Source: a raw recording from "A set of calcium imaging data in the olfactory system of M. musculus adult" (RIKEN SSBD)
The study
In vivo two-photon GCaMP imaging of sensory neuron cell bodies, their axon terminals in olfactory bulb glomeruli, and mitral/tufted (M/T) cells, comparing activity during nasal airflow (natural breathing, artificial sniffing or continuous flow) and during odors at several dilutions.

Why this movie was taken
It is one recording of many, not chosen for what it shows. A living, tracheotomized adult mouse expressing GCaMP3 (brighter when calcium rises) receives valeraldehyde 1:100 for 12 s under artificial sniffing, one cycle per 0.6 s. Odor, dilution, sniff cycle and M/T dendrites in glomeruli are inferred. Stimulus and breathing traces are absent; onset at about 55 s is inferred from other trials. Both panels show the same 346 x 24 µm strip, 0.66 µm per pixel. Top: fluorescence, fixed contrast, lightly smoothed. Bottom: dF/F against the mean of 48-53 s, 4 µm blur: black no change, red +30%, yellow +80%, white +150% or more, blue -25%, cyan -50%. Frames are 0.096 s apart, each the mean of 3 scans, from 48.0 to 75.9 s of an 81 s recording. Motion, bleaching and detector offset are uncorrected.

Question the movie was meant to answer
Does M/T calcium signal in this strip change around the odor exposure or with the sniff cycle, and if so where and when?

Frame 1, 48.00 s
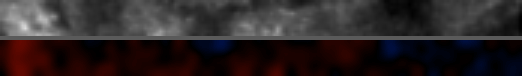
Mitral and tufted (M/T) cells are the olfactory bulb's output neurons. Each usually sends an apical dendrite into one glomerulus, where axons from sensory neurons sharing one odorant receptor release glutamate onto its tuft. Local interneurons inhibit both the sensory terminals and the M/T cells, so output reflects excitation minus inhibition. Calcium enters M/T dendrites through voltage-gated channels and NMDA receptors, and GCaMP3 reports it with a lag of some hundreds of milliseconds. In other work, sensory neurons also respond to airflow pressure, so odorless sniffs can drive the bulb rhythmically. Tracheotomy separates breathing from nasal airflow, letting the experimenter impose a 0.6 s sniff. Valeraldehyde, expected near 55 s, will test whether odor changes the level or rhythm of M/T calcium.

For now the strip appears to be in its pre-odor state. GCaMP3 signal is concentrated in several mottled patches, probably dendritic tufts of neighboring glomeruli, separated by dimmer tissue. The brightest patch, at one end, sits slightly above its baseline, by about 8% on average and 12% at most; elsewhere, departures are within a few percent and mixed in sign. That rise could be sniff-driven or spontaneous activity, but tissue motion or noise could also produce it, and one frame cannot assign a sniff phase.

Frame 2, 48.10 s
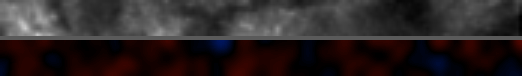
The M/T dendrites show no convincing calcium event over this interval. The excess in the brightest tuft shrinks from about 8% to 3% within 0.1 s, leaving weak departures of both signs along the strip. In beating heart cells GCaMP3 signals take about 0.2 s to decay (PMC4630588), so losing most of a rise in half that time is hard to explain by dendrites clearing calcium after a burst. The bright points within that tuft also change relative brightness, one fading while a neighbor strengthens, which fits noise or slight tissue movement better than a shared change in synaptic drive.

That weakens the case for sniff-driven or spontaneous activity there. The interval covers only about one-sixth of a sniff cycle, so a slower airflow rhythm remains possible, but it would need to recur every 0.6 s to stand out from this flicker.

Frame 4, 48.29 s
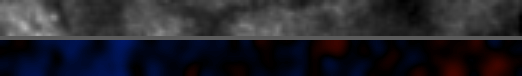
The M/T tufts may be passing through a small trough in calcium. Over 0.2 s, the brightest tuft, the dim tissue beside it and the next tuft go from about 3% above baseline to about 3-5% below. The fall builds in the same direction over this interval, while tissue toward the opposite end stays mixed or slightly above baseline. Independent photon noise would not lower so wide a region together, so it no longer explains all of the flicker, as my last note leaned toward.

A waning sniff-driven input could do this as GCaMP3 releases calcium. But the dip crosses the gap between tufts instead of following one glomerulus, so a slight focus shift, perhaps from the animal's own breathing or pulse, or a change in shared neuropil signal is at least as likely. Glomerulus-specific inhibition fits poorly. Rebounds every 0.6 s would favor the sniff rhythm.

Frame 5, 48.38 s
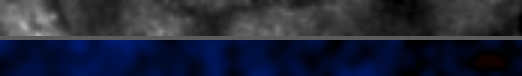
The shallow trough now covers most of the strip. The middle M/T tufts, mixed or near baseline 0.1 s ago, slip roughly 5-10% below it along with the dim tissue between them, while the region already low gets little deeper. The far tuft loses most of its slight excess but ends close to baseline. So the dip has widened more than it has deepened.

A drop shared by several glomeruli, which presumably receive different receptor inputs, argues further against inhibition of one tuft. It could be the falling phase of airflow-driven input common to many glomeruli, with GCaMP3 unbinding calcium between sniffs. However, the middle tufts showed no large preceding rise to decay from, and the gaps dim with them, so a small focus shift or brightness fluctuation remains at least as plausible. The 0.4 s seen so far is still less than one sniff cycle; a coordinated recovery, repeated every 0.6 s, would favor the neural explanation.

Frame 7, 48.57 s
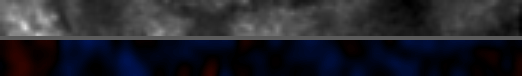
The M/T dendrites in the brightest tuft seem to be leading a recovery from the shared trough. Over 0.2 s this tuft climbs in two steps from about 5% below baseline to about 3% above, and 6% at its brightest. The dim tissue beside it stays slightly low, so the rise stops near the tuft's border. The middle tufts begin to recover mainly in the second step and end near or just under baseline.

A fresh airflow-driven burst of glutamate release could raise calcium this fast, and one glomerulus may respond earlier or more strongly than its neighbors. The tuft was also modestly high about 0.57 s ago, close to one 0.6 s sniff. That makes a sniff rhythm somewhat more likely than I judged, but two peaks of a few percent do not establish it, and a bright-textured tuft is also sensitive to slight focus shifts. Another peak near 49.2 s would strengthen the case for a rhythm, though periodic tissue motion could mimic it.

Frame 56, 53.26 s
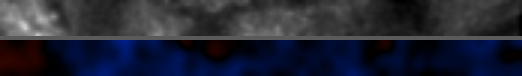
The M/T dendrites remain in their pre-odor state, but over these 5 s the strip settles into a weak, regular rhythm at the sniff period. Crests of the whole strip recur about every 0.60 s, from 48.76 to 52.97 s. Each tuft swings only about 3-4% either side of baseline, with no lasting rise. In the last full cycle, most of the strip rises from a low at 52.59-52.68 s to about 2% above baseline by 52.97 s and is about 3% low again by 53.26 s.

Airflow-driven receptor input reaching many glomeruli could do this; in anesthetized mice, two-thirds of tufted cells and fewer mitral cells lock to baseline sniffs (PMC7378796). Sideways movement is a poor explanation, because any sniff-paced shift of the tissue is only about 0.1 µm or less. Focus movement remains possible, since the gaps take part as much as the tufts, and so does shared neuropil signal. The brightest tuft is a little out of step: averaged over these cycles it crests about 0.17 s before the rest, although in the last cycle it was still low as tissue farther along rose.

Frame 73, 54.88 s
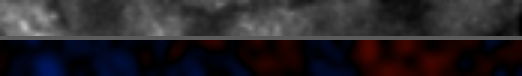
The M/T dendrites show no odor response yet, and the strip goes through another swing with sniff timing. From a shared low about 5% under baseline at 54.40 s, the middle and far tufts climb to about 2-6% above it by 54.69-54.78 s, then begin to subside. This crest comes about 1.8 s after the one near 52.97 s, or three 0.6 s cycles, so the rhythm keeps its pace. A pulse of airflow-driven glutamate release reaching many glomeruli could produce it.

The brightest tuft does not join in: it sits about 5% low at the crest, whereas at 53.26 s it was slightly high while the rest was low. Glomeruli can follow the sniff at different phases, or inhibition could be stronger there. However, the dim gap before the far tuft rises as much as the tufts do, which fits focus movement, or shared out-of-focus neuropil signal, at least as well. The crest precedes the inferred 55 s onset and is already fading, so valeraldehyde need not be involved.

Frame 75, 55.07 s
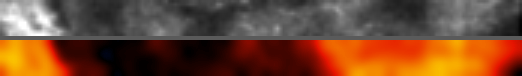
M/T dendrites in at least two places now switch on strongly, very probably in response to valeraldehyde. Within 0.2 s the brightest tuft climbs from slightly below baseline to about 60% above it, and the far third of the strip reaches about 40-65%. Both rises are clear by 54.98 s and steepen in the next 0.1 s, as expected if odor-driven receptor axons release a burst of glutamate and the dendrites fire, loading GCaMP3 with calcium.

The middle tufts stay within about 10% of baseline, and the brightest tuft's response stops sharply at its border. Such selectivity fits glomeruli with differently tuned receptors; inhibition could also hold the middle down. Tissue movement is a poor explanation, because the bright points stay in place while intensifying. The dim gap before the far tuft also rises, perhaps from M/T processes or out-of-focus signal, with its low baseline inflating the percentage. Whether this outlasts one sniff remains open.

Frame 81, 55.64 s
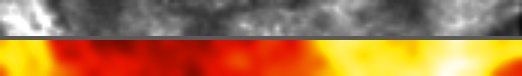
The M/T dendrites now respond across the whole strip, and the odor response starts to show the sniff rhythm. The brightest tuft peaks near 90% above baseline at 55.17-55.26 s, sinks to about 55% by 55.55 s, then jumps back to roughly 85%. That second rise comes about 0.6 s after the first began, as expected if each sniff delivers a new pulse of valeraldehyde and glutamate release. The far third climbs past 100% and dips only slightly before reaching about 150% at its peak, so calcium there outlasts one sniff and probably accumulates.

The middle tufts are not unresponsive, as my last note implied: they start about 0.1 s later, reach 35-60% near 55.36 s, then ease to 20-35% without yet rebounding. Weaker receptor input or early inhibition could cause this delay. Their dim gaps rise too, so shared neuropil may contribute. Movement may exaggerate the brightest tuft's quick fall, but not the overall increase.

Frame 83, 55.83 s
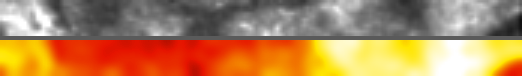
The second odor-laden sniff now seems to reach the M/T dendrites of the middle tufts, after the brightest tuft has begun to fade. The middle rises from about 20-35% to roughly 30-50% above baseline. Its side nearest the far third climbs first, and the side nearest the brightest tuft joins mainly in the last 0.1 s. Meanwhile the brightest tuft eases from about 85% to 70%. The middle also lagged in the first cycle, so the repeat favors a real phase difference between glomeruli. Weaker or slower receptor input, or early inhibition, could delay it.

The far third keeps climbing, and the core of its tuft now exceeds 150%, the top of the scale. Calcium there is probably being added faster than the dendrites clear it and GCaMP3 releases it. Bright points hold their positions, arguing against movement as the main cause, but the dim gaps rise too, so shared neuropil may still contribute. Two cycles remain a short test of the rhythm.

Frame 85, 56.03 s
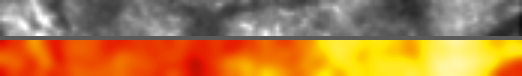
The M/T dendrites of the brightest tuft are between odor-driven bursts, and calcium there falls quickly. The tuft drops from about 70% to 45% above baseline in 0.2 s, below its first trough of about 50%. Weaker drive from adapting receptor axons, or inhibition building over the first sniffs, could deepen it. The loss is uneven: the strand near the tuft's border stays near 50-55% while the rest dims more. GCaMP3 signals decay over about 0.2 s in beating heart cells (PMC4630588), so a fall of this speed needs no help from a focus shift.

The middle tufts fall out of step again. The one nearest the brightest tuft rises to about 40% by 55.93 s and then holds; its neighbor stays near 55%. The dim tissue between the brightest and middle tufts crests with them, so this lag need not belong to particular glomeruli and may include a shared diffuse signal. The far third now turns over, easing from above 150% to about 110-125% at its core, still far above baseline, so calcium carries over between sniffs. A third rise is due near 56.2 s.

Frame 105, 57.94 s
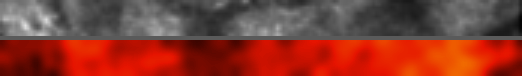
The M/T dendrites keep following the sniff about 3 s into the odor, but on a lower calcium level. Three more pulses crest in the brightest tuft, near 56.3, 57.0 and 57.55 s. In the latest it jumps from about 22% to 55% above baseline within 0.2 s, then sinks to about 15% by 57.94 s. The far third rises with it, its core reaching about 110% against more than 150% earlier, and falls back to about 40%. This upstroke starts about 2.4 s after the first, or four sniffs. Each sniff after the first lifts the brightest tuft by a similar 30 points or so, so its lower peaks reflect a sinking floor more than weaker pulses. The large opening load of calcium is draining, probably as receptor adaptation or inhibition trims the sustained drive.

The middle tufts crest late again: they are lowest, near 20-25%, at about the time of that peak and reach about 32% some 0.2-0.3 s later. Slower receptor input or early inhibition fits this lag. However, a lag of about 0.15 s existed before odor, and the gaps share the middle's timing, so movement or neuropil may contribute to it.

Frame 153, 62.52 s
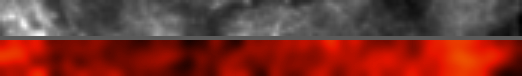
The M/T dendrites still follow the sniff about 7.5 s into the odor, one pulse per 0.6 s throughout the interval, but much of the calcium carried between sniffs has gone. The far tuft now swings between about 15% and 42% above baseline, against roughly 40% and 91% around 57.55-57.94 s. The brightest tuft climbs to about 43% and falls to about 9%. Its upstroke starts near 62.2 s, about twelve sniffs after the first. The rise per sniff has changed little in the brightest tuft, 34 points against 33, and modestly in the far tuft, 27 against 34, so the floor has sunk more than the pulses have weakened.

Receptor adaptation, stronger inhibition, or both probably trim the sustained drive; glutamate input to M/T dendrites itself adapts in many glomeruli (PMC8059884). Uniform bleaching fits poorly, because the far tuft's peak halves while the brightest tuft's falls by about a fifth. The tissue has also slid by up to about 1 µm since 56 s, so a focus change may bias these levels.

The middle tufts lose most of their response: they are at 3-10% when the brightest tuft peaks, then recover to about 15-20%. Inhibition or delayed, weaker input fits, but the gaps dip too, so movement or neuropil remains possible.

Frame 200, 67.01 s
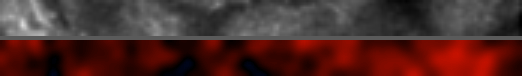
The M/T dendrites still take up calcium with each sniff near the end of the presumed 12 s odor exposure, and the pulses have nearly settled. The brightest tuft and the far tuft peak about 35% above baseline near 66.54-66.63 s, somewhat below the 42-43% of 4.5 s ago. Each still rises by about 30 points per sniff, roughly three times the full pre-odor swing. Both fall to about 8-9% by 66.92 s, little lower than before, so the loss of carried-over calcium has nearly stopped. Adaptation and inhibition probably did most of their work earlier, leaving a balance in which each sniff evokes a similar pulse.

The middle tufts keep their lag, from about 4-8% at that peak to about 15% at 66.73-66.82 s. The dim tissue beside the brightest tuft shares the late timing, so movement or neuropil probably contributes. By 67.01 s the far third is rising again, on schedule, to about 20%. The brightest tuft, which gained about 20 points in the first 0.1 s of the previous upstroke, gains only about 2. That may mean weaker odor drive, but one frame cannot show it, and whether this sniff still carries valeraldehyde is unknown.

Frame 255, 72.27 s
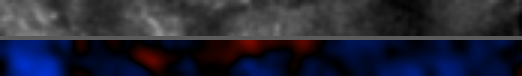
The M/T dendrites have lost their odor response, as expected once valeraldehyde stops arriving. The brightest and far tufts give one last weak pulse, to about 13% and 22% at 67.11 s, and then sink through baseline by about 67.5 s. By 72.27 s the brightest tuft sits about 10-13% below baseline, nearly flat across the sniff cycle. The far third swings from about 6-9% low to near baseline at 72.08-72.17 s, then sinks again. The middle shares this small crest, which resembles the pre-odor rhythm; weak airflow drive or tissue movement could produce it.

The undershoot could reflect lingering inhibition, or adapted receptor axons giving less resting drive. However, the brightest tuft's points have dimmed and softened, while a curved strand in the neighboring middle tuft has sharpened and stands about 10-20% above baseline. The tissue is also displaced by about 0.5-1 µm from its pre-odor position, a slide that began during odor. The same map of dimmed and sharpened places follows odor in other trials of this field, so it is tied to the exposure, not random drift. Odor-evoked blood flow, known in the bulb (PMC6405955), might move the tissue, but this is a guess. Bleaching would not spare the middle. The undershoot alone therefore does not establish suppression of M/T cells.

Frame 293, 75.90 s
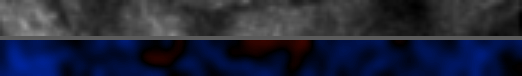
The M/T dendrites stay without an odor response about 9 s after valeraldehyde presumably stopped, but a weak, sniff-paced swing persists, with crests about every 0.6 s through the interval. Over the latest cycle, the middle tufts and the gap beyond them climb from a low of about 2-3% under baseline near 75.4 s to about 1-4% above it at 75.71-75.80 s, then sink by 75.90 s; the far third rises only from about 10% to 3-5% below.

This crest falls six 0.6 s cycles after the one near 72.1 s. The rhythm follows the odor pulses' schedule by about 0.14 s, as it did before odor, and the middle tufts' odor-time crests came only slightly later, at 0.17-0.20 s. So much of the middle's odor-time lag probably belongs to this background rhythm, not to slower odor input. Airflow-driven glutamate release could produce it, but the curved strand changes brightness within the cycle, so focus movement may contribute.

The brightest tuft hardly joins the crest and recovers only partly, from about 12% below baseline just after odor to 8-11% below. Fading inhibition or adaptation, or tissue returning slowly toward its earlier position, could explain that.

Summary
Odor-activated receptor axons release glutamate onto M/T dendrites in glomeruli, while interneurons limit the drive; GCaMP3 reports the resulting calcium. Before odor, the strip carried only a shared rhythm at the 0.6 s sniff period, about 3-4% either side of baseline. At 54.98-55.07 s, M/T dendrites in the brightest tuft and far third switched on abruptly, and the middle followed 0.1-0.2 s later. The brightest tuft reached about 85-90% above baseline and the far core over 150%. A second sniff re-excited the brightest tuft by 55.64 s. Calcium then pulsed with every sniff on a falling floor: in the brightest tuft it fell from about 50% to 5-9%, while each sniff still added about 30 points. By 66.5 s both strong regions peaked near 35%. Receptor adaptation, growing inhibition or both probably drained the sustained part. A last weak pulse came at 67.11 s, and the response was gone by about 67.5 s. Afterward the weak rhythm remained, with the brightest tuft about 10% below baseline.

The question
The movie answers clearly that calcium changes with the inferred odor exposure: it rises across the strip from 54.98 s, most in the brightest tuft and far third, and ends near 67.5 s. Sniff-paced modulation during odor is also clear: 21 pulses at a 0.6 s period in both strong regions, the last one weak. Without stimulus or airflow traces, the phase within the sniff stays inferred. A weak 0.6 s rhythm before and after odor is also real. Outside the brightest tuft it trails the odor pulses' schedule by a fixed 0.11-0.15 s, and it does so in three other trials of this field, so it is tied to the sniff. Whether it is neural is answered only partly. Sideways tissue movement at the sniff period before odor is about 0.1 µm or less, too little to explain it, but focus movement is not excluded, and the gaps take part as much as the tufts.

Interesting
1. The rise per sniff stayed near 30 points in the brightest tuft from the second sniff to the twentieth, while the floor beneath it fell from about 50% to under 10%. A lasting component may adapt while the sniff-by-sniff drive persists, keeping sniff timing sharp during a long odor. Confidence is moderate; tissue displacement may bias the floor. Glutamate input to M/T dendrites itself adapts in many glomeruli (PMC8059884), so imaging glutamate and calcium together, and blocking GABA receptors, would separate input adaptation from inhibition.

2. The middle tufts crested about 0.2 s after the brightest tuft during odor, but had nearly the same lag, and only slightly smaller swings, before it. The far tuft instead moved from that background timing into step with the brightest tuft while odor lasted. So the middle may receive mainly a slow odor rise on top of the background rhythm, which argues against reading its lag as an odor code. Confidence is moderate, since gaps share this timing. Changing the sniff period, with a calcium-insensitive label to track movement, would test it.

3. The brightest tuft fell to about 11% below baseline within 0.6 s of the last pulse. Three other trials show the same undershoot in the same place, and the tuft starts each trial at a similar brightness, so bleaching and random drift do not explain it. Suppression of M/T cells is possible, but the tissue also shifted by about 1 µm during odor in each trial, changing which structures were in focus, so confidence is low. Motion-corrected volumes, clean-air trials and different odor durations would test it.

